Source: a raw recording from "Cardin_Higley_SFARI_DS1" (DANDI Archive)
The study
MeCP2 regulates gene expression; its loss causes Rett syndrome and its excess causes MECP2 duplication syndrome. The authors used widefield calcium imaging in awake, head-fixed mice to compare large-scale neocortical activity in control, MeCP2 knock-down and MeCP2 overexpression animals.

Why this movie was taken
It is one of many recordings collected for that comparison, not chosen for what it shows, and may be uneventful. The mouse is a male from the CRISPR MeCP2 overexpression group. The dorsal neocortex, both hemispheres, is seen from above; the view may be rotated or mirrored. GCaMP brightens with pooled neural activity, and each pixel pools many cells. Left: fluorescence, fixed contrast, gamma 0.7. Right: dF/F against each pixel's clip mean, -2.3% (black) to +4.5% (white), smoothed, with dim and noisy pixels damped. The authors corrected for blood flow; midline and rear-vein changes are likely residual blood signal, and mottling is noise. No motion or bleaching correction was added. The clip has 200 frames over 0 to 59.7 s, three raw frames (10 Hz) averaged per frame, about 0.3 s apart. Spatial scale is not recorded. No stimulus is listed. Wheel speed, in 2 s means, is 0 except 4 cm/s at 6-8 s; face movement ranges from 11 to 36 (0-100 session scale), highest at 8 bins' end (16-18 s) and at 6-8 s (35).

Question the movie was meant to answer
How does fluorescence across the dorsal cortex vary over this minute, where and when, and does any change accompany the mouse's recorded movements?

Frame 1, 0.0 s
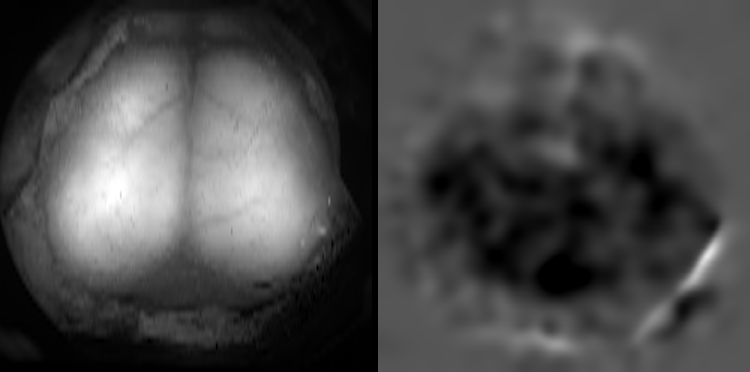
The two hemispheres of a living mouse neocortex lie side by side here, separated by the midline vessel, with finer vessels branching over the surface. The narrower end is probably frontal and the broad end posterior, where visual and retrosplenial areas would lie. When neurons fire, calcium enters them and GCaMP brightens, so each pixel pools the activity of many cell bodies and their processes. Local circuits, long-range and callosal connections, thalamic input and neuromodulators such as acetylcholine and noradrenaline shape this activity. In other awake mice, running and facial movement usually raise it over much of the dorsal cortex. Excess MeCP2, a chromatin-binding regulator of gene expression, could shift this balance, but one animal without a control cannot show that.

At the start, the cortex is in a relatively quiet state: dF/F is below the clip mean across most of both hemispheres, especially in middle and posterior areas, and closer to the mean frontally. The wheel is still, which fits low arousal but does not prove it. The deepest dip, at the rear midline, is probably residual blood signal. The raw brightness differences between regions more likely reflect expression and illumination than activity.

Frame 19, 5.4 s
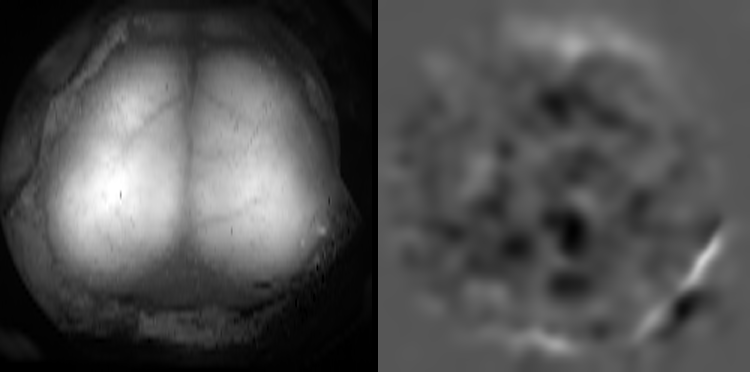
The cortex leaves its initial low state, with pooled activity recovering toward the clip mean across both hemispheres. The deficit is still broad until 1.2 s, at about 1% below the mean, and most of it lifts in one step by 1.5 s. By 4.2-4.5 s much of the medial cortex and one hemisphere sits near or slightly above the mean, while the posterolateral part of the other stays lower. The cortex then slips back to about 0.5% below the mean at 4.8-5.1 s, and a mild, widespread deficit remains at 5.4 s.

A change this broad and bilateral, taking seconds, probably reflects a shift in shared drive, from neuromodulators or thalamocortical and callosal input, rather than one sensory area responding. It happens while the wheel is still, so running did not cause it; a slow rise in arousal is possible but untested here. Incompletely corrected blood volume could contribute, especially as the rear-midline dip also shrinks over these seconds. The mismatch along one posterolateral window edge stays constant while the cortex recovers, so displacement of that margin does not explain the change. The brightening at the frontal rim lies in dim tissue and cannot confidently be called neural.

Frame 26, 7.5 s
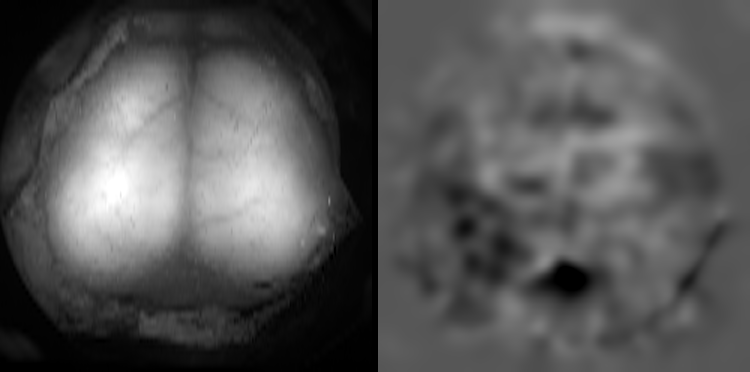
Neurons across both hemispheres become active together in a strong burst, centred on middle cortex. Within 0.3 s, dF/F there goes from just below the mean to 3.5-4% above it. The activity then holds at about 3-4% until 6.6 s, larger in one hemisphere and roughly half as strong frontally, before falling over the next 0.9 s. Paired mid-cortical patches stand out as it shrinks at 6.6-6.9 s. By 7.5 s one side's middle cortex is still about 1% up, while posterolateral cortex of the other is below the mean.

The burst roughly coincides with the 6-8 s run and raised face movement, beginning just before that bin, though 2 s means cannot order them. Probably motor commands, limb and trunk feedback and an arousal surge sustain it together; the patches may include limb and trunk somatosensory cortex. The steep rise and second-long fall suit GCaMP better than slow blood flow. One posterolateral margin shifts during the run and does not return, while the opposite frontal margin stays put, so something moved locally; so small an in-plane shift would change middle cortex by only a few tenths of a percent. The rear-midline flash may be motion or blood: large draining veins lose blood early in locomotion in other mice (PMC11931294), which would brighten them, and the later dip fits refilling.

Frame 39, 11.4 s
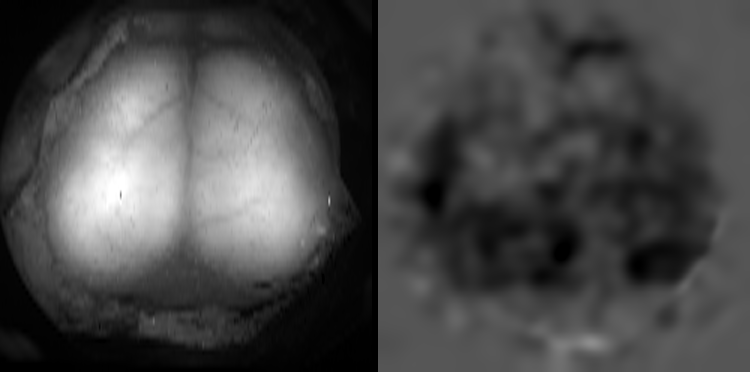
The cortex sinks into a broad low state within about two to four seconds of the run. Pooled activity is near or slightly above the clip mean at 7.8-8.1 s and slips to or just below it by 8.7 s. By 9.6 s roughly paired areas of middle cortex are about 1% below the mean in both hemispheres, and by 9.9 s the deficit has spread abruptly through posterior cortex. It is deepest at 11.1 s, at 1.5-2% below in middle and posterior cortex. At 11.4 s it eases in middle cortex, more in one hemisphere, but persists posteriorly; frontal cortex is less affected throughout.

Probably the arousal-related and thalamic drive behind the burst has withdrawn. Because the burst raises the clip mean, GCaMP decay alone would leave resting cortex somewhat below it, but the trough is lower than the cortex was just before the run, so recurrent inhibition or synaptic fatigue may deepen it. The main alternative is blood: in other mice locomotion raises cortical haemoglobin from about 2 s after onset, while the draining veins first lose it (PMC11931294), and extra haemoglobin absorbs light, so incomplete correction could mimic this delayed dip. The midline brightening at 7.8-9.6 s, and the rear-midline dip that fades by 9.0-9.6 s and returns from 9.9 s, are probably such vascular residue.

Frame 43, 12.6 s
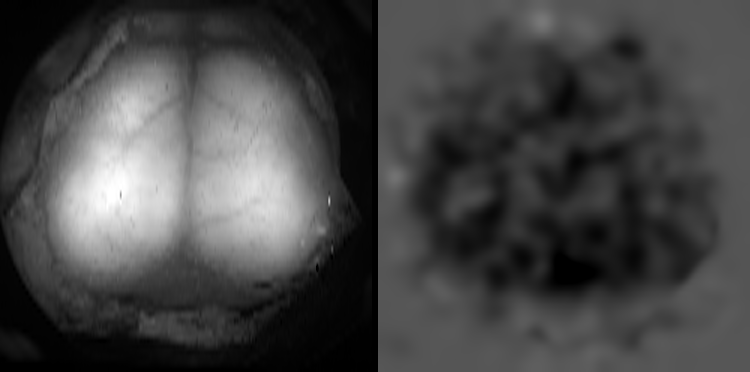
Neurons across both hemispheres fire together in a second brief burst, this time with the wheel still. Pooled activity jumps from the low state to above the mean over much of the cortex by 11.7 s. By 12.0 s it concentrates in paired mid-cortical patches near the midline, much like the late phase of the run burst. Only small remnants persist at 12.3 s, and by 12.6 s the cortex is broadly low again, now including parts of frontal cortex.

Callosal coupling and shared thalamic input probably synchronise the two sides. Locomotion is therefore not required; a small postural or limb movement missed by the wheel could drive these possibly somatosensory or motor areas, as could spontaneous activity. So prompt a response makes lasting synaptic fatigue a weaker explanation for the preceding trough. The rear-midline flash at 11.7 s, reversing to a deep dip by 12.6 s, is probably blood or motion, which may also contribute to the first widespread brightening; the paired patches look more neural.

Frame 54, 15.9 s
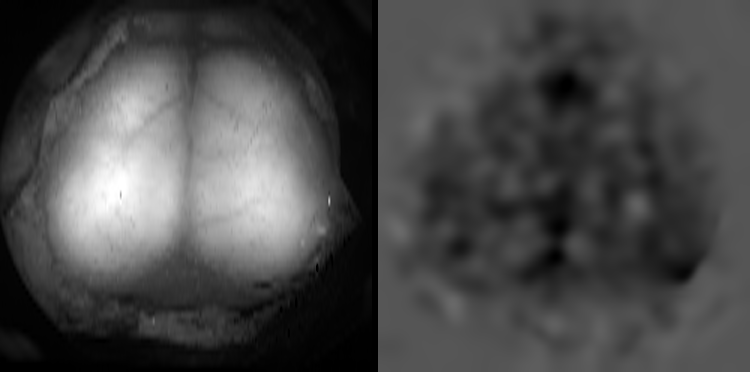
The cortex stays in its low state, with no new burst. Pooled activity recovers partway by 13.5-14.1 s, to roughly 0.6-0.8% below the clip mean, when posterior medial cortex and the frontal-to-middle part of one hemisphere come closest to the mean while the other hemisphere's middle cortex lags. The deficit then creeps back to about 0.9% at 14.4-14.7 s, deepens to about 1.2% across both hemispheres at 15.3 s and eases only slightly by 15.9 s. The wheel is still throughout and face movement is low in the 14-16 s bin, so these swings probably reflect weak, fluctuating shared drive during quiet wakefulness, though slow blood-volume oscillation could look similar.

The low state now resembles the clip's start, so it may be this cortex's ordinary resting level, lying below a mean that the bursts have raised; active inhibition is not required to explain it. The dips along the frontal and rear midline at 15.9 s are probably vascular, and the small bright spots are no larger than the mottling.

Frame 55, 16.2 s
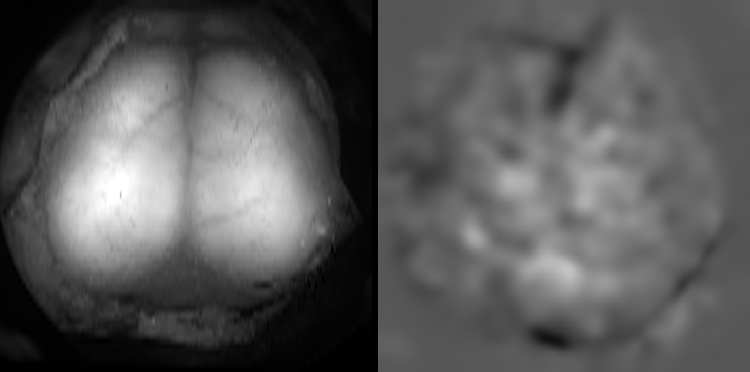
Neurons across both hemispheres become more active together for a third time, again with the wheel still. Within 0.3 s, pooled activity goes from the low state to modestly above the clip mean over most middle and posterior cortex. It is strongest in patches on both sides of the midline, while lateral cortex of one hemisphere stays low. So far the rise is weaker than the run burst.

It falls at the start of the 16-18 s bin, when face movement is highest in the clip. Whisking or grooming-like movement, with sensory feedback and an arousal surge, could therefore supply the shared drive, though a 2 s mean cannot show which came first. This supports the idea that bursts do not need locomotion.

The bright rear-midline patch is probably blood signal or motion. Sharp dark lines at the frontal and posterolateral window edges suggest the brain shifted, which may also add to the cortical brightening.

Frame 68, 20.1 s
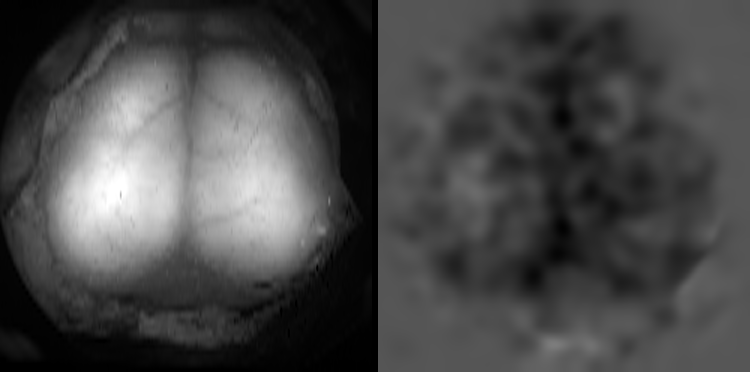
Neurons in middle and posterior cortex of both hemispheres become still more active, and the third rise peaks at 16.5 s at just over 2% above the mean in middle cortex. That matches the second burst at its peak and is larger in posterior cortex, though well short of the run burst. Paired patches beside the midline persist at 16.8 s, broader in one hemisphere. By 17.4 s activity is a more even elevation of about 1% across middle cortex, and by 18.0 s it is near the clip mean. The rise therefore outlasts the second burst, and it falls within the 16-18 s bin of highest face movement, so continuing facial movement and raised arousal probably sustain it. Frontal-rim and edge changes at 17.1-17.4 s mean brain motion still contributes.

The decline is mild and patchy at 18.9 s, then steep by 19.5 s, when the deficit spans both hemispheres and reaches frontal cortex. At 20.1 s one hemisphere's lateral part has eased, but the midline stays deepest. Withdrawn arousal drive probably explains part of this. However, a trough again follows movement by seconds, and its deepest line now follows the midline vessel, which strengthens the case for added residual blood signal.

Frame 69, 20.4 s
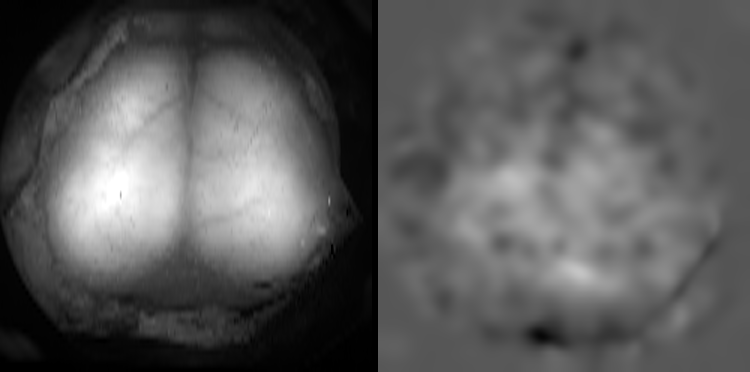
Neurons across both hemispheres become more active together for a fourth time, ending the low state within 0.3 s while the wheel is still. Pooled activity rises from well below the clip mean to modestly above it over middle and posterior cortex, including tissue beside the midline, while frontal and far lateral cortex only return to about the mean. The rise is more diffuse than the paired patches of the earlier bursts, which fits a shared thalamic or neuromodulatory drive better than activation of one sensory area.

Such a fast reversal is hard to explain by blood volume alone, so the preceding trough was probably at least partly neural. However, dark lines have returned at the posterolateral and rear window edges, as in the run burst and the third rise. The mouse probably made a small body movement that shifted the brain; this could both trigger the activity and inflate the signal. The bright rear-midline patch is probably blood or motion.

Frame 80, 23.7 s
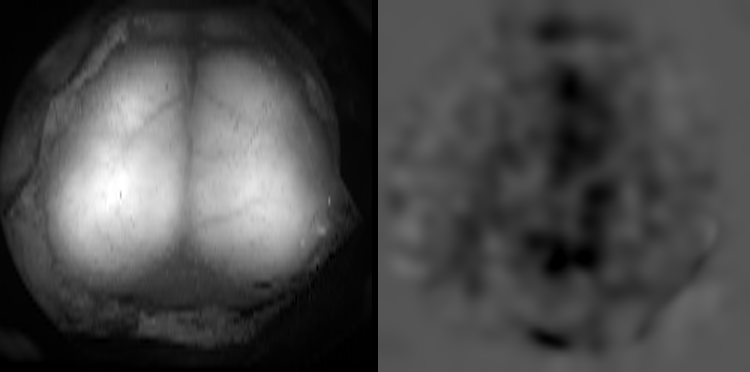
The fourth rise peaks at 20.7 s and is short-lived. Middle and posterior cortex of both hemispheres reach about 1.6-1.8% above the mean, with visual and other posterior areas now as active as the middle, while frontal cortex hardly takes part. Pooled activity returns to about the clip mean by 21.0 s, and neurons across middle cortex are in a low state by 21.6-21.9 s. The deficit eases from 22.2 s and gives way at 22.8 s to a weak bilateral rise of roughly 0.5-0.9%, which has faded by 23.4 s. The wheel is still throughout, so this cycle of about two seconds probably reflects shared thalamic or neuromodulatory drive waxing and waning during quiet wakefulness.

The dip at 23.7 s has a different layout: it is deepest along the frontal midline and in a pair of rear medial spots, while much of lateral cortex stays nearer the mean. This pattern follows the midline vessels, so residual blood signal is the likelier cause, although reduced activity in medial areas such as retrosplenial cortex could contribute.

The posterolateral margin shifts most at 20.4-20.7 s and relaxes only partly afterwards, so a small body movement with the fourth rise remains likely.

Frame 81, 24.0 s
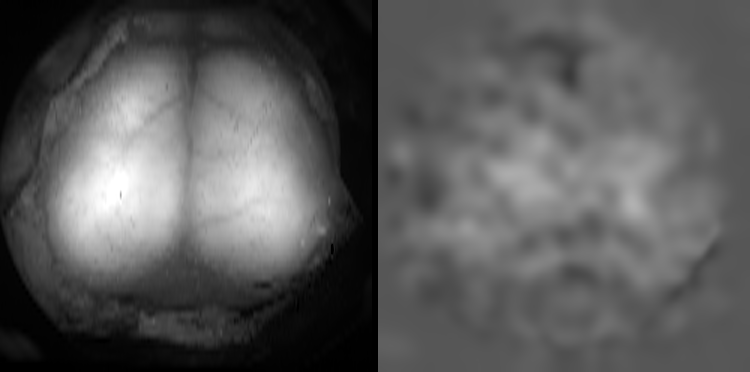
Neurons in middle cortex of both hemispheres become more active together for a fifth time, with the wheel still. Within 0.3 s, pooled activity goes from at or below the clip mean to roughly 2% above it in a patch on each side of the midline. Posterior and lateral areas rise less, and frontal cortex only returns to about the mean. The patches lie roughly where the earlier bursts concentrated, so the same bilateral network, possibly limb and trunk somatosensory cortex, is probably recruited again through callosal and shared thalamic input. A small unrecorded movement or spontaneous activity could start it.

The rise looks more neural than some earlier ones, because no bright rear-midline flash comes with it and the faint posterolateral edge line was already there.

The medial dip at 23.7 s has nearly gone, leaving a remnant at the frontal midline; so fast a reversal makes slow blood volume a weaker explanation than I gave, with brief motion, pulsation or reduced medial activity still possible.

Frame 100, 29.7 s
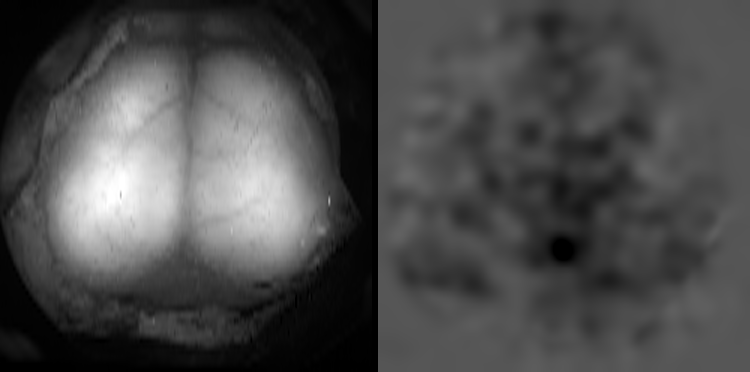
The fifth rise comes in two stages, and its second stage is the larger. Pooled activity in middle cortex ebbs to about 0.5% above the mean by 24.6 s, then neurons are recruited again: the elevation moves toward the lateral part of one hemisphere at 24.9 s and peaks at 25.2 s. There it is roughly 2.3% above the mean through middle and lateral cortex on one side, about half that on the other, and it includes frontal cortex. Lateral somatosensory cortex, perhaps including whisker areas, may be involved, and face movement is moderately raised in the 24-26 s bin. Both hemispheres are near the mean by 25.8 s. Middle cortex is low at 26.1-26.7 s, near the mean at 27.0 s, low again by 27.9 s, partly eased at 28.8 s and low medially and posteriorly at 29.7 s. The wheel is still, so waning arousal or thalamic drive could explain this.

At 24.6-25.5 s the frontal rim brightens while the rear midline darkens deeply, suggesting the brain shifted front to back, with blood signal added. A milder version at 27.0 s brings no cortical rise, and a shift alone would not favour one side, so the cortical elevation is probably largely neural. The compact rear-midline dip at 29.7 s is probably venous.

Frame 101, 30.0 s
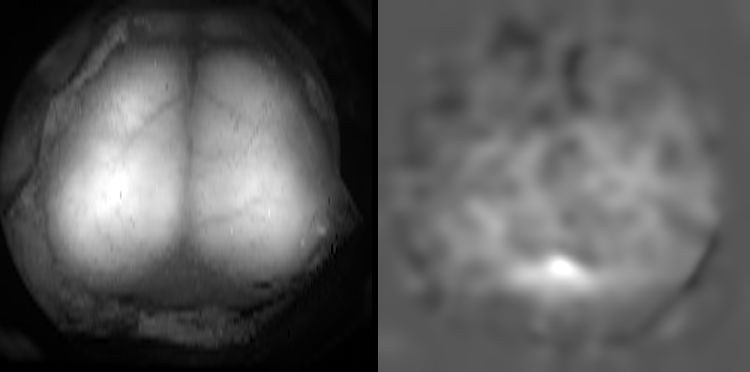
Neurons across middle and posterior cortex of both hemispheres probably become more active together for a sixth time, with the wheel still. Within 0.3 s, pooled activity goes from the low state to roughly 1-2% above the clip mean, while frontal cortex stays mixed, near or below it. The rise is weak and diffuse, closer to the fourth rise than to the paired patches of the run burst, which fits a brief shared thalamic or arousal drive better than one sensory area responding.

This rise is less securely neural than the fifth. The rear midline flashes and spreads along the posterior cortical border, where the large venous sinuses probably run, while dark lines appear at the posterolateral edge and beside the frontal midline. A small body movement probably shifted the brain, and may also have triggered the activity. Because the rear-midline dip reversed within 0.3 s, I was too confident in calling it venous; motion at the vessel border is at least as likely.

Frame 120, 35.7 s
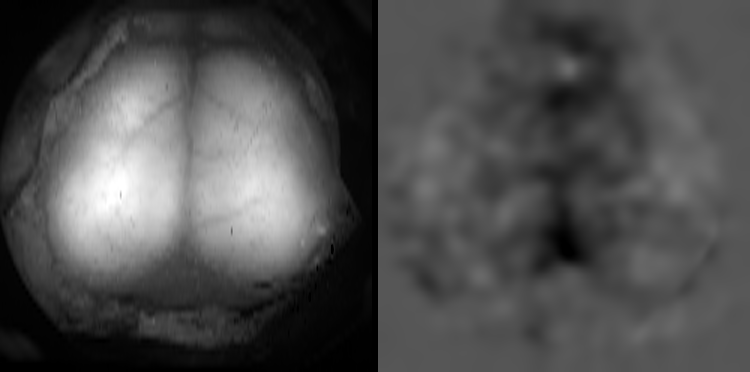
The sixth rise grows before it ends. At 30.3 s neurons across both hemispheres reach nearly 3% above the mean in paired areas of middle cortex and about 2% posteriorly, with frontal cortex about 1% up, so it is the strongest rise since the run burst. Some 1-2% remains at 30.6 s, spread evenly across the two sides, and pooled activity is near the mean by 30.9 s. This layout now resembles the paired patches of earlier bursts, which suggests the same bilateral network; face movement is moderately raised in the 30-32 s bin, so a small movement with its arousal probably drives it.

Activity then slips unevenly through 31.8-33.0 s. By 33.9 s the deficit spans both hemispheres, including frontal cortex, and it has largely lifted by 34.8 s without a new burst. A dark band at the frontal rim at 34.8 s suggests a small brain shift, so motion may contribute to that recovery.

At 35.7 s the reduction is mainly medial, while lateral cortex stays near or slightly above the mean. It runs along the midline and forks at the rear, as the dorsal venous sinuses would, and resembles the 23.7 s dip. Residual venous blood signal is therefore the likelier cause, perhaps with vessel displacement. Reduced activity in retrosplenial and medial frontal cortex remains possible beneath it.

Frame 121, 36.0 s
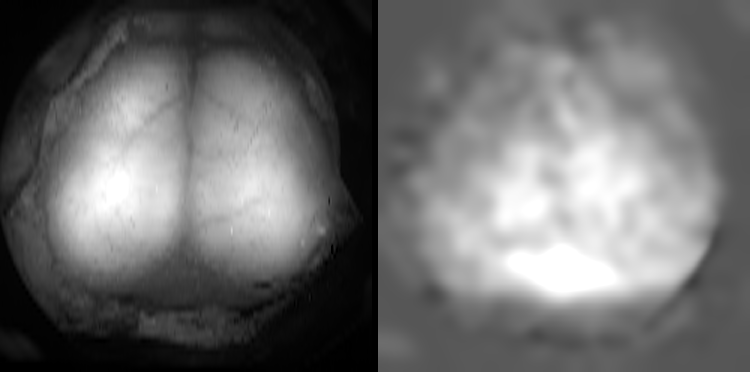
Neurons across both hemispheres become active together for a seventh time, in the strongest rise since the run burst, again with the wheel still. Within 0.3 s, pooled activity climbs from near or below the clip mean to roughly 3.5-4% above it in broad patches on each side of the midline. Posterior cortex rises almost as much, so visual and retrosplenial areas probably join, while lateral cortex reaches about 2% and frontal cortex about 1.5%. The wheel misses a likely cause: face movement in the 36-38 s bin is the third highest of the clip. Whisking or a body twitch with an arousal surge could recruit this bilateral network; in other mice, brief whisking without locomotion comes with subtle whole-body twitches and pupil dilation (PMC13326863).

The rear midline flashes to the top of the scale along the posterior border and a dark line edges the posterolateral window, so a small movement or a change in venous blood probably adds to the posterior signal. A shift within the image plane as small as that seen at the edge cannot produce most of the rise in middle cortex.

The forked midline dip vanished too quickly for slow venous blood, so I favoured that explanation too strongly at 35.7 s. Midline dips also preceded several earlier rises, so they may partly mark the start of a movement.

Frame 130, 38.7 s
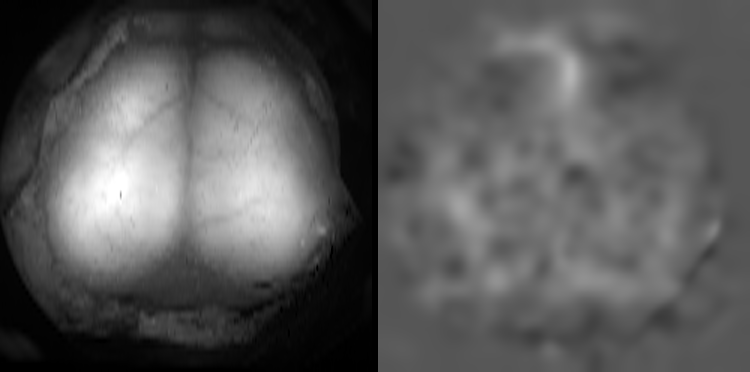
The seventh burst fades over about 0.6 s into a lasting, moderate elevation instead of the low state. Middle cortex is still above 2% at 36.3 s and about 1% at 36.6 s. Pooled activity then stays roughly 0.5-1% above the mean across both hemispheres, dimming briefly in middle cortex at 37.5 s. A second, smaller bilateral rise follows at 38.1 s, when middle cortex reaches about 1.5% and frontal cortex about 1%, and at 38.7 s the cortex is still some 0.6-0.8% up.

The wheel is still, but face movement is high in the 36-38 s bin and moderately raised in the next, so continuing facial movement and arousal probably sustain this activity, much as in the third rise. The rear midline stays bright too and flares again at 38.1 s, so vessel signal or motion may add to the elevation, especially posteriorly. No trough has followed so far, which fits drive that continues instead of withdrawing.

The frontal rim brightens at 37.2 s and darkens at 37.8 s, and a bright arc follows one hemisphere's frontal edge and midline at 38.7 s. These probably reflect small shifts or vessel signal rather than frontal activity.

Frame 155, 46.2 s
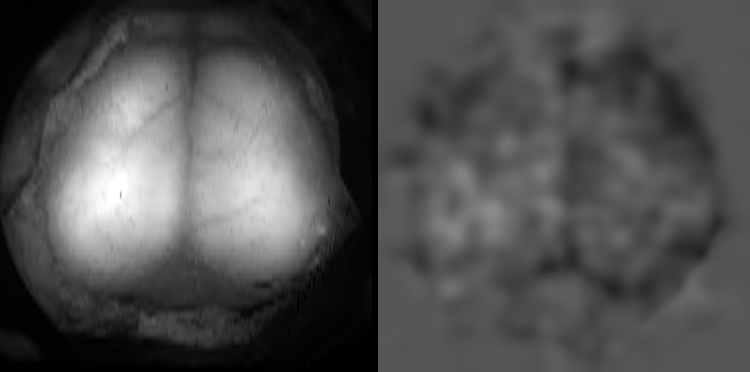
Neurons across both hemispheres make two brief rises within three seconds, separated by low states, again with the wheel still. The elevation after the seventh burst ends at 39.0 s, and a low state of about 0.5-1% lasts from 39.3 s until 42.0 s, mostly medial at 41.1 s, so that burst did have a delayed trough.

The eighth rise starts at 42.3 s and peaks at 42.6 s, at roughly 2.5% in middle and nearly 3% in posterior cortex, and is over by 43.2 s. By 45.0 s medial cortex falls again, wider than the midline vessel, so reduced retrosplenial and medial activity probably adds to any blood signal.

A ninth rise follows at once: lateral cortex leads at 45.3 s while the midline is still low, and at 45.6 s both hemispheres are about 2.5-3% up in middle and posterior cortex. It decays through 1-1.5% at 45.9 s to near the mean at 46.2 s, when one hemisphere is higher and the dark lateral rim of the other suggests a sideways shift.

Both rises reach further back than the paired patches, so visual and retrosplenial areas probably join through shared thalamic or arousal drive; face movement is middling in both bins. The rear midline flashes strongly each time, so vessel signal or motion probably inflates their posterior part.

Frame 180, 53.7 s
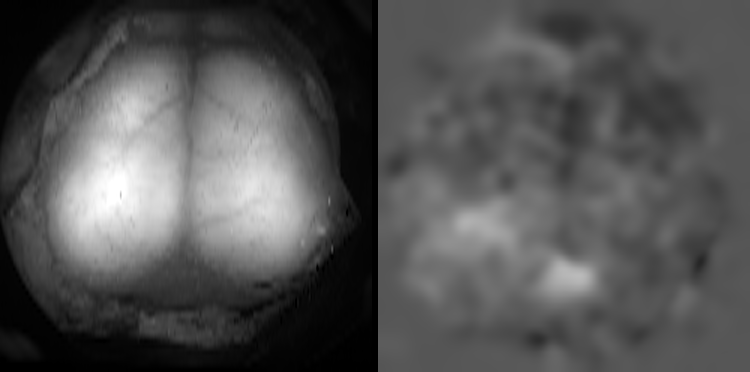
Neurons across both hemispheres become active together in a tenth rise, again with the wheel still. Before it, activity rebounds at 46.5 s to over 1% in middle cortex and 2% posteriorly in one hemisphere, lingers posteriorly until 47.1 s, and gives way to a low state that is deepest in paired middle areas at 47.7 s and lasts until 49.2 s.

The tenth rise begins at 49.5 s, when frontolateral cortex of both hemispheres is slightly ahead of middle cortex, and peaks at 49.8 s at nearly 3% in the middle, 2% posteriorly and about 1.5% frontally. So broad a rise, starting with frontal areas, fits an arousal or motor-related drive better than limb feedback alone. The rear midline flashes at 49.5 s and fades as the cortex peaks, so the flash and the rise differ in time course and are partly separable.

A second wave of about 1% at 50.7-51.0 s, in the bin of raised face movement, is again strongest in posterolateral cortex of one hemisphere. Activity is near or below the mean by 51.3 s and low in middle cortex at 52.5-53.1 s. At 53.7 s only that hemisphere's posterolateral cortex rises, perhaps visual or posterior somatosensory areas, while the rear midline flashes without a bilateral rise.

